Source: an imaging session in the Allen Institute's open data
# Three loud cells, a quiet majority, and dendritic events cut short by the next picture

In this patch of a mouse's primary visual cortex, three neurons out of 117 produced nearly two-thirds of the detected calcium signal from cell bodies while the animal ran and watched pictures. A typical neighbour gave one detectable signal every three or four minutes. Between the cells stood thin profiles, probably dendrites rising from deeper neurons. They sometimes produced large, long events in the gaps between pictures, and the arrival of the next picture appeared to switch those events off.

The mouse also supplied an experiment of its own. After 44 minutes it gave up the task but kept running, and ten minutes later it stopped running too. The circuit barely noticed the first step. At the second, the loud cells faded and the quiet majority became more active.

## The circuit and the session

Excitatory neurons in layer 2/3 of primary visual cortex combine input from layer 4, from one another and from distant areas, and pass the result to higher visual cortex. Each responds to particular features in a small part of the visual field. Their layer is also crossed by the apical dendrites of deeper pyramidal cells, which climb towards the surface to collect long-range input.

This Allen Institute session imaged one plane, 175 µm deep, 31 times a second, in a four-month-old male whose excitatory neurons made the calcium indicator GCaMP6f. A brief rise in fluorescence, called a transient here, mostly reflects a burst of spikes. Single spikes are often missed, so a quiet cell need not be silent. Response sizes are percentage changes in fluorescence. Judged by eye, the plane held 117 cell bodies and 31 probable dendrites.

A natural picture flashed for a quarter of a second, followed by half a second of grey, over and over. The mouse earned water by licking when the picture changed to another of a set of eight. Occasionally a flash was omitted. The mouse had trained on different pictures and had met these in five earlier sessions. Grey screen came before and after the hour of pictures, and a short repeated film ended the session.

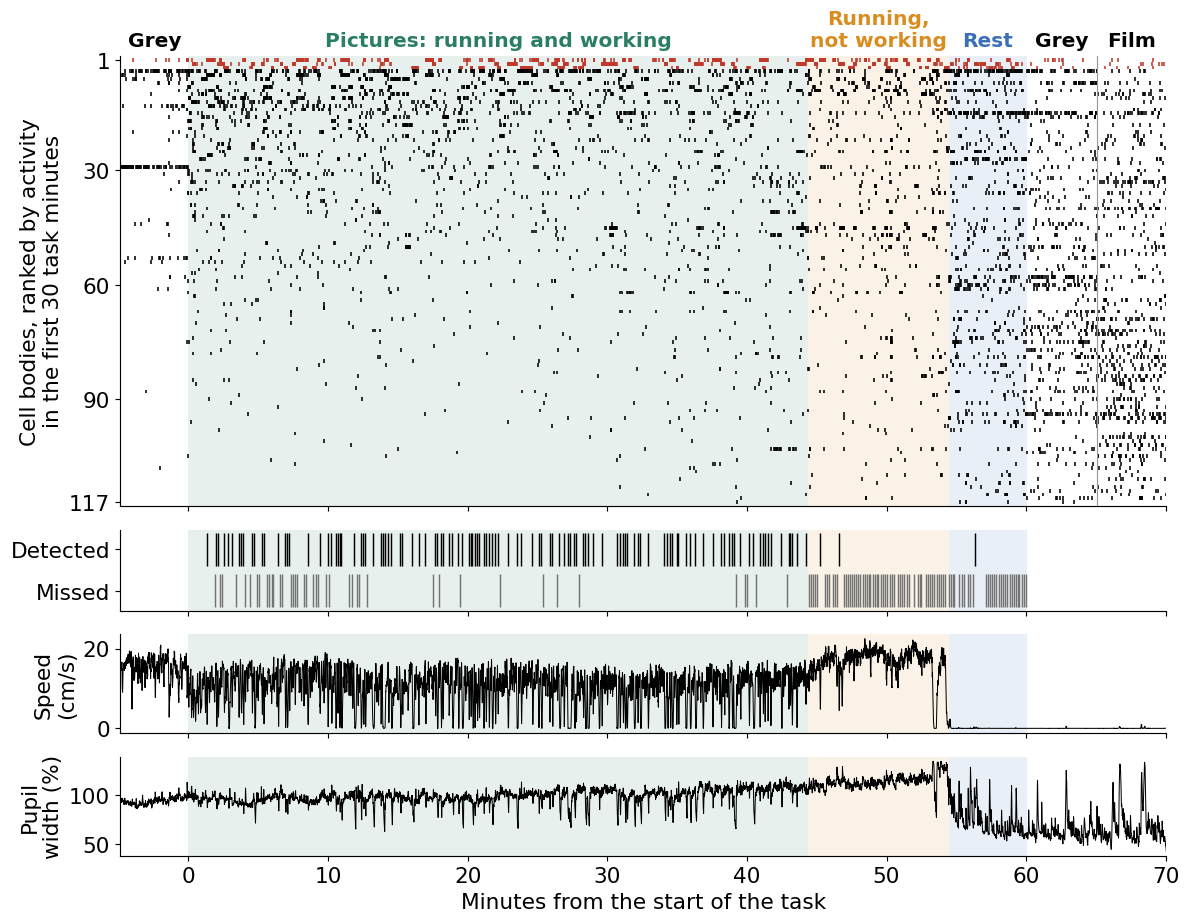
Each tick in the top panel is a transient, with the three loud cells in red. For 44 minutes the mouse detected 118 of 160 changes (74%), against licks on 6 of 23 sham changes. Afterwards it detected 3 of 89. While it ran without working, its median speed rose from 12 to 18 cm/s and its pupil widened, so this was not drowsiness. When it finally came to rest, the pupil narrowed by about 40%. The pictures continued for another five and a half minutes.

## Three cells dominate the response to the pictures

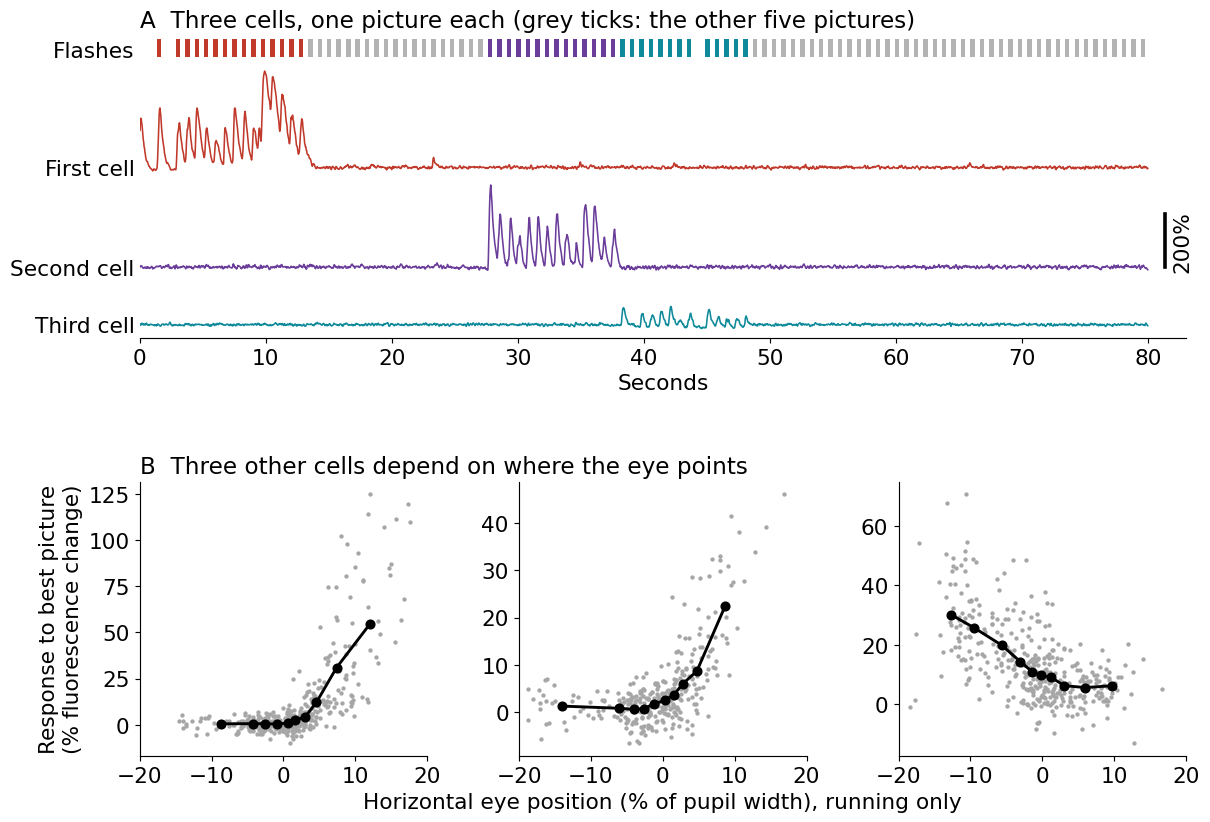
Activity in the cell bodies rose 65 to 100 ms after a picture appeared. A repeated flash drew a transient from just one of the 117 on average, and 42% of such flashes drew none. Twenty-nine cells, called picture cells below, had a reliable mean response above 2% to some picture. Only eleven exceeded 5%, and each of those did so for a single picture.

Three cells stood far above the rest (panel A). They answered 99%, 96% and 88% of the flashes of their own picture, and about 1% or fewer of the others. Together they supplied 30% of the cell bodies' transients and 65% of their summed size. The indicator exaggerates bursts, so their share of spikes is probably smaller.

The first flash of a changed picture evoked twice the response of later repeats in the median picture cell. The excess had gone by the next flash. A single omitted flash raised the following response by about half, which suggests that much of the change signal is recovery from adaptation. Omissions themselves evoked almost nothing.

Being loud did not make these cells indispensable. The cell bodies identified which of the eight pictures was on screen on 66% of held-out flashes while the mouse worked, where chance is 12.5%. Without the loud three they still reached 58%. The surrounding neuropil, the mesh of axons and dendrites, reached 70% (61% away from the loud cells), so much picture information lies outside the visible bursts.

Nor was loudness a fixed trait. During the film, which the mouse watched at rest, the three gave only about one transient a minute. Nine cells that had been quiet during the task followed the film reliably, the best with a correlation of 0.85 between repeats. The likely explanation is narrow tuning with a high threshold: eight pictures happen to fit very few receptive fields. Other work also finds natural images carried by a few highly responsive neurons (Nature Communications 2020, PMC7018721).

## Eye position predicts whether some cells answer

Some cells looked erratic, responding during one run of their picture and ignoring the next. Much of this followed the eye, which wandered horizontally over a range of about a fifth of the pupil's width during running (panel B above).

Sixteen of the 29 picture cells followed eye position after allowing for speed, pupil size, repetition and time in the session. In five it predicted 31 to 61% of the flash-to-flash variance in held-out data. One cell averaged 0.3% in the quarter of flashes with the eye furthest to one side, and 37% in the quarter at the other extreme. When the eye jumped between two successive flashes, this cell's response jumped with it (correlation 0.71 over 24 jumps).

Eleven cells favoured one direction and five the other, which argues against a general effect of arousal. The most eye-sensitive cells showed no such dependence during their non-preferred pictures. Receptive fields were not mapped, but the eye probably slides an effective feature into or out of them. Much of what looks like noise in these neurons would then be a faithful report of a shifted retinal image.

## Cells that share a picture fluctuate together

Across all pairs of cell bodies, responses to repeats of one picture varied almost independently, with a mean correlation of 0.01. Strong responders that preferred the same picture were different. The nine such pairs averaged 0.25 while their picture was showing, against 0.03 when one of these cells was paired with a strong responder to another picture.

Eye position, running, pupil, slow drift and the common neuropil signal accounted for part of this. A correlation of 0.15 remained, against zero for the mismatched pairs. Most pairs were 120 to 310 µm apart, too far for light to spill between them, and these kept a correlation of 0.12.

Such scattered partners may share input or excite one another. The evidence is modest, since the nine pairs come from just three groups of three cells, and two cells are more easily seen to covary when both are driven.

## Probable dendrites produce long events between pictures

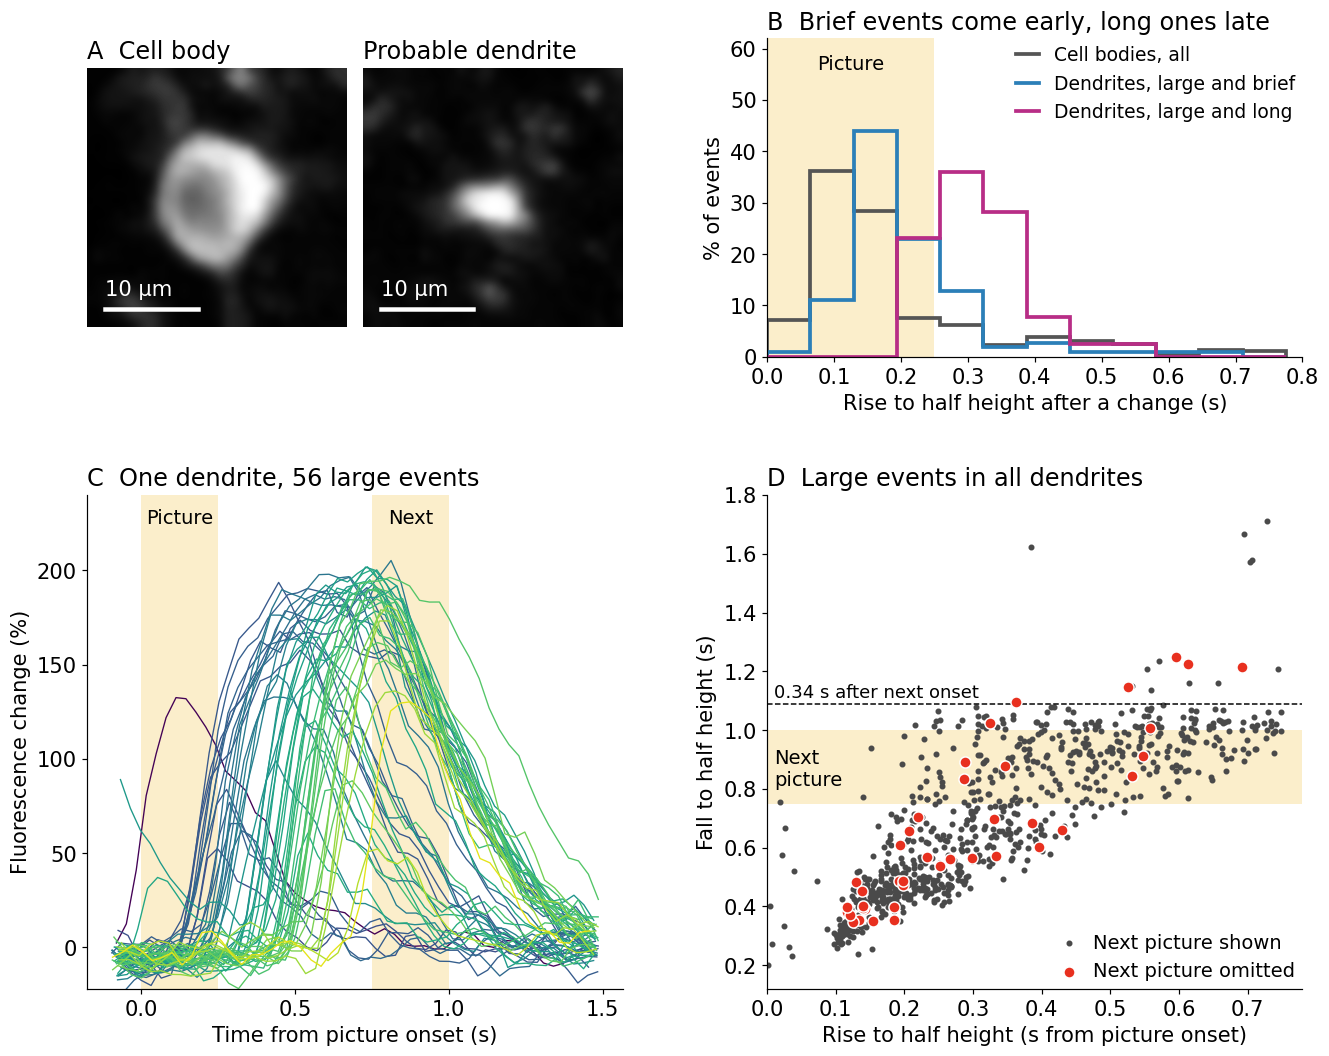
The 31 thin profiles had bright cores about 4 µm across, whereas cell bodies measured about 12 µm (panel A). They look like apical dendrites cut in cross-section, although their parent cells were not seen.

Their large events, those above 50%, typically lasted 0.3 s at half height, like those of cell bodies. A quarter were long, lasting at least 0.45 s, against about a sixth in cell bodies. Twenty dendrites produced 207 long events during the hour of pictures, and the typical one doubled the fluorescence and lasted 0.55 s. In some dendrites they climbed to nearly the same ceiling each time (panel C), which could reflect either an all-or-none event or a saturated indicator.

Four-fifths of the long events reached half height only after the picture had gone. After a change they did so at a median of 0.31 s, against 0.14 s for cell bodies (panel B). The dendrites were not simply slow, since their large brief events rose at 0.18 s. A change made long events four to five times as likely as a repeat did, and large brief ones about four times. While the mouse was running or working, changes were 5% of flashes but preceded 20% of long events.

The long events showed no link to reward or the decision to lick. While the mouse worked they occurred at 0.21 per detected change and 0.19 per missed change, and image motion was at its usual level around them. They were also far too rare to be a dependable change detector. When transients of all sizes are counted, individual dendrites did not favour changes significantly more than cell bodies did.

In layer 5 neurons of this area, calcium signals in the upper apical dendrite probably reflect high-frequency bursts or strong input to the dendritic tuft (eLife 2019, PMC6974354). The long events may therefore be sustained bursts or dendritic calcium plateaus in deeper cells, set off most easily by fresh, unadapted input.

## The next picture cuts the dendritic events short

The dendritic events began at widely varying times, but those that lasted until the next flash ended together (panels C and D). Of 204 large events still rising or near their peak when the next picture appeared, 191 had fallen to half height within 0.34 s. Their decline was under way a median of 0.13 s after the picture's onset, just after the cell bodies began to respond.

This is more than a consequence of limited duration. Had each dendrite's event durations been unrelated to their starting times, about 54 events would have outlasted that limit. Only 13 did, fewer than in any of 5,000 shuffles. The pattern held in fluorescence without neuropil correction, and without the most prolific dendrite. Cell bodies showed no such sharp limit.

Omitted flashes offer a direct test, though a small one. Twelve events were above half height when an expected picture failed to appear. Five outlasted the limit, against 4% when the picture came. The picture trims something already brief, however: on the opening grey screen, large events ended unaided within about 0.8 s. The rule also had exceptions: one dendrite carried five events straight through the next picture.

My guess is that each flash recruits a wave of inhibition that ends whatever the deeper cells were sustaining. Somatostatin-expressing Martinotti cells are known to inhibit apical dendrites (eLife 2019, PMC6422636), and layer 1 interneurons can suppress dendritic spikes in auditory cortex (Neuron 2018, PMC6226614). Inhibition at the parent cell body would serve equally well. No inhibitory cells were recorded here. If the guess is right, each new view clears the lingering activity left by the last.

A few cell bodies also used the gaps. The most selective fired in about a third of the gaps after one particular picture and in under 1% after any other. It stayed silent in the gap after an omitted flash, which makes its activity an after-response to the picture and not an anticipation of the next.

## Picture cells follow running more than the task

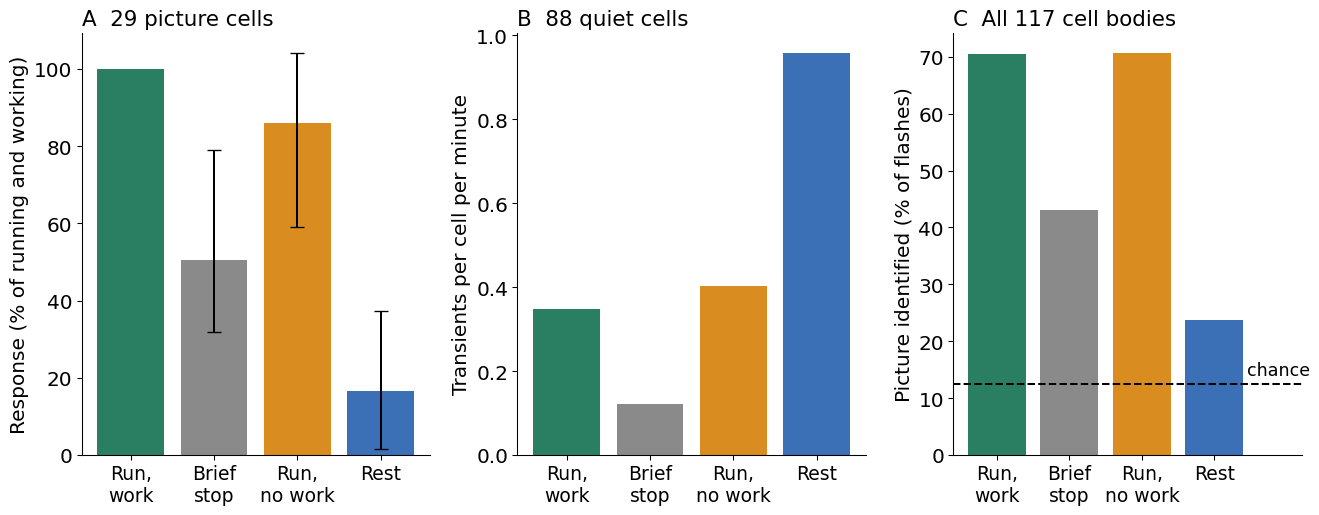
Giving up the task did little to the picture cells. Their median response during running without work was 86% of its level across the working period (panel A, with whiskers spanning the middle half of cells). Against the last quarter-hour of work alone it was 104%, so the small loss was probably a slow decline already under way. Responses to changes fell by 12%, which was not significant. Repeated pictures could be identified on 70% of flashes during working runs and 71% afterwards (panel C).

Brief stops mattered much more. The working mouse often halted for between half a second and five seconds, nearly always to lick. During these stops the median response halved, 28 of the 29 cells responded less, and identification fell to 43%. The size of the effect varied: the three loud cells kept 79%, 46% and 50% of their responses. Allowing for eye position, licking, repetition and time left a median loss of 37%. Nine cells were individually significant, all in the same direction.

The loss was present within the first second of a stop, before the pupil had narrowed. Four-fifths of the flashes in stops followed a reward, but the loss was similar in unrewarded stops and outlasted the licking, whereas licking during running cost nothing. Fast running gave no more gain than slow running. Locomotion therefore seems to act like a quick switch on visual gain. Such gain is well known, although whether it works by releasing excitatory cells from inhibition is disputed (eLife 2016, PMC5030095).

## Lasting rest hands activity to the quiet majority

When the mouse stopped for good, the picture cells fell to 17% of their working response. Yet the population did not fall silent. Between the last five and a half minutes of steady running and an equal period of rest, transients in cell bodies rose from 0.9 to 1.4 per cell per minute. Seventy cells became more active and 32 less. The summed size of all transients rose by about a fifth, while the loud trio's share of it dropped from 55% to 13%.

The 88 cells that had been least active in the first half-hour, which include 12 of the picture cells, went from 0.40 transients a minute during running without work to 0.96 at rest (panel B). Brief stops had done the opposite, lowering their rate from 0.35 to 0.12. A pause and a rest therefore look like different cortical states, although the wheel is still in both.

Activity at rest said little about which picture was showing. Identification fell to 24%, and reached only 30% when the patterns were learned from rest itself. During running, 73% of transients arose between 30 and 300 ms after flash onset, and at rest only 42%. Yet the flashes still paced the resting cells: about 0.2 s after each picture vanished, transients briefly fell to less than half their average rate.

Two rivals deserve weight. The eye settled almost wholly outside its running range, which probably cost the eye-sensitive cells some of their drive. But in the few flashes with roughly matched eye positions the loud cells still kept only about a fifth of their responses, and the quiet cells stayed active on the blank screen that followed. The imaged plane also drifted during the hour, and the quiet cells' rate had been creeping up. Across the transition itself, however, nine cells in ten changed their baseline brightness by about 3% or less.

A plausible mechanism is that the aroused, running cortex both amplifies well-matched input and suppresses spontaneous bursts, and that lasting rest removes both effects. This transition happened once, so stillness, low arousal and satiety cannot be separated.

## Before a lick, the cells report the picture and little else

The mouse licked a median of 0.48 s after a change. Between 50 and 200 ms, the cells tuned to the new picture responded slightly more strongly on changes it went on to detect. Measured from the level just before the change, a randomly chosen detection outranked a randomly chosen miss about 63% of the time. Allowing for speed, pupil, eye position and time left about 60%, not reliably above the 50% of chance. Misses were also a doubtful comparison, since 30 of the 42 fell in the first quarter-hour and over a third were followed by a late lick.

Mistaken licks had no visible signature. Before 171 licks at an unchanged picture, the response was the same as before flashes the mouse ignored, and the whole population predicted these licks at chance (51%). The legs gave more warning: the mouse was already slower before the flash, at 11 against 14 cm/s. These errors look like guesses prepared elsewhere, with no sign that this patch had signalled a false change.

The patch was also a poor guide to which pictures the mouse found easy. Two pictures were the favourite of no picture cell. One was the picture the mouse detected worst (10 of 20 changes), and the other was the one it detected best (20 of 21). The animal presumably draws on far more cortex than this one small window in one session can show.

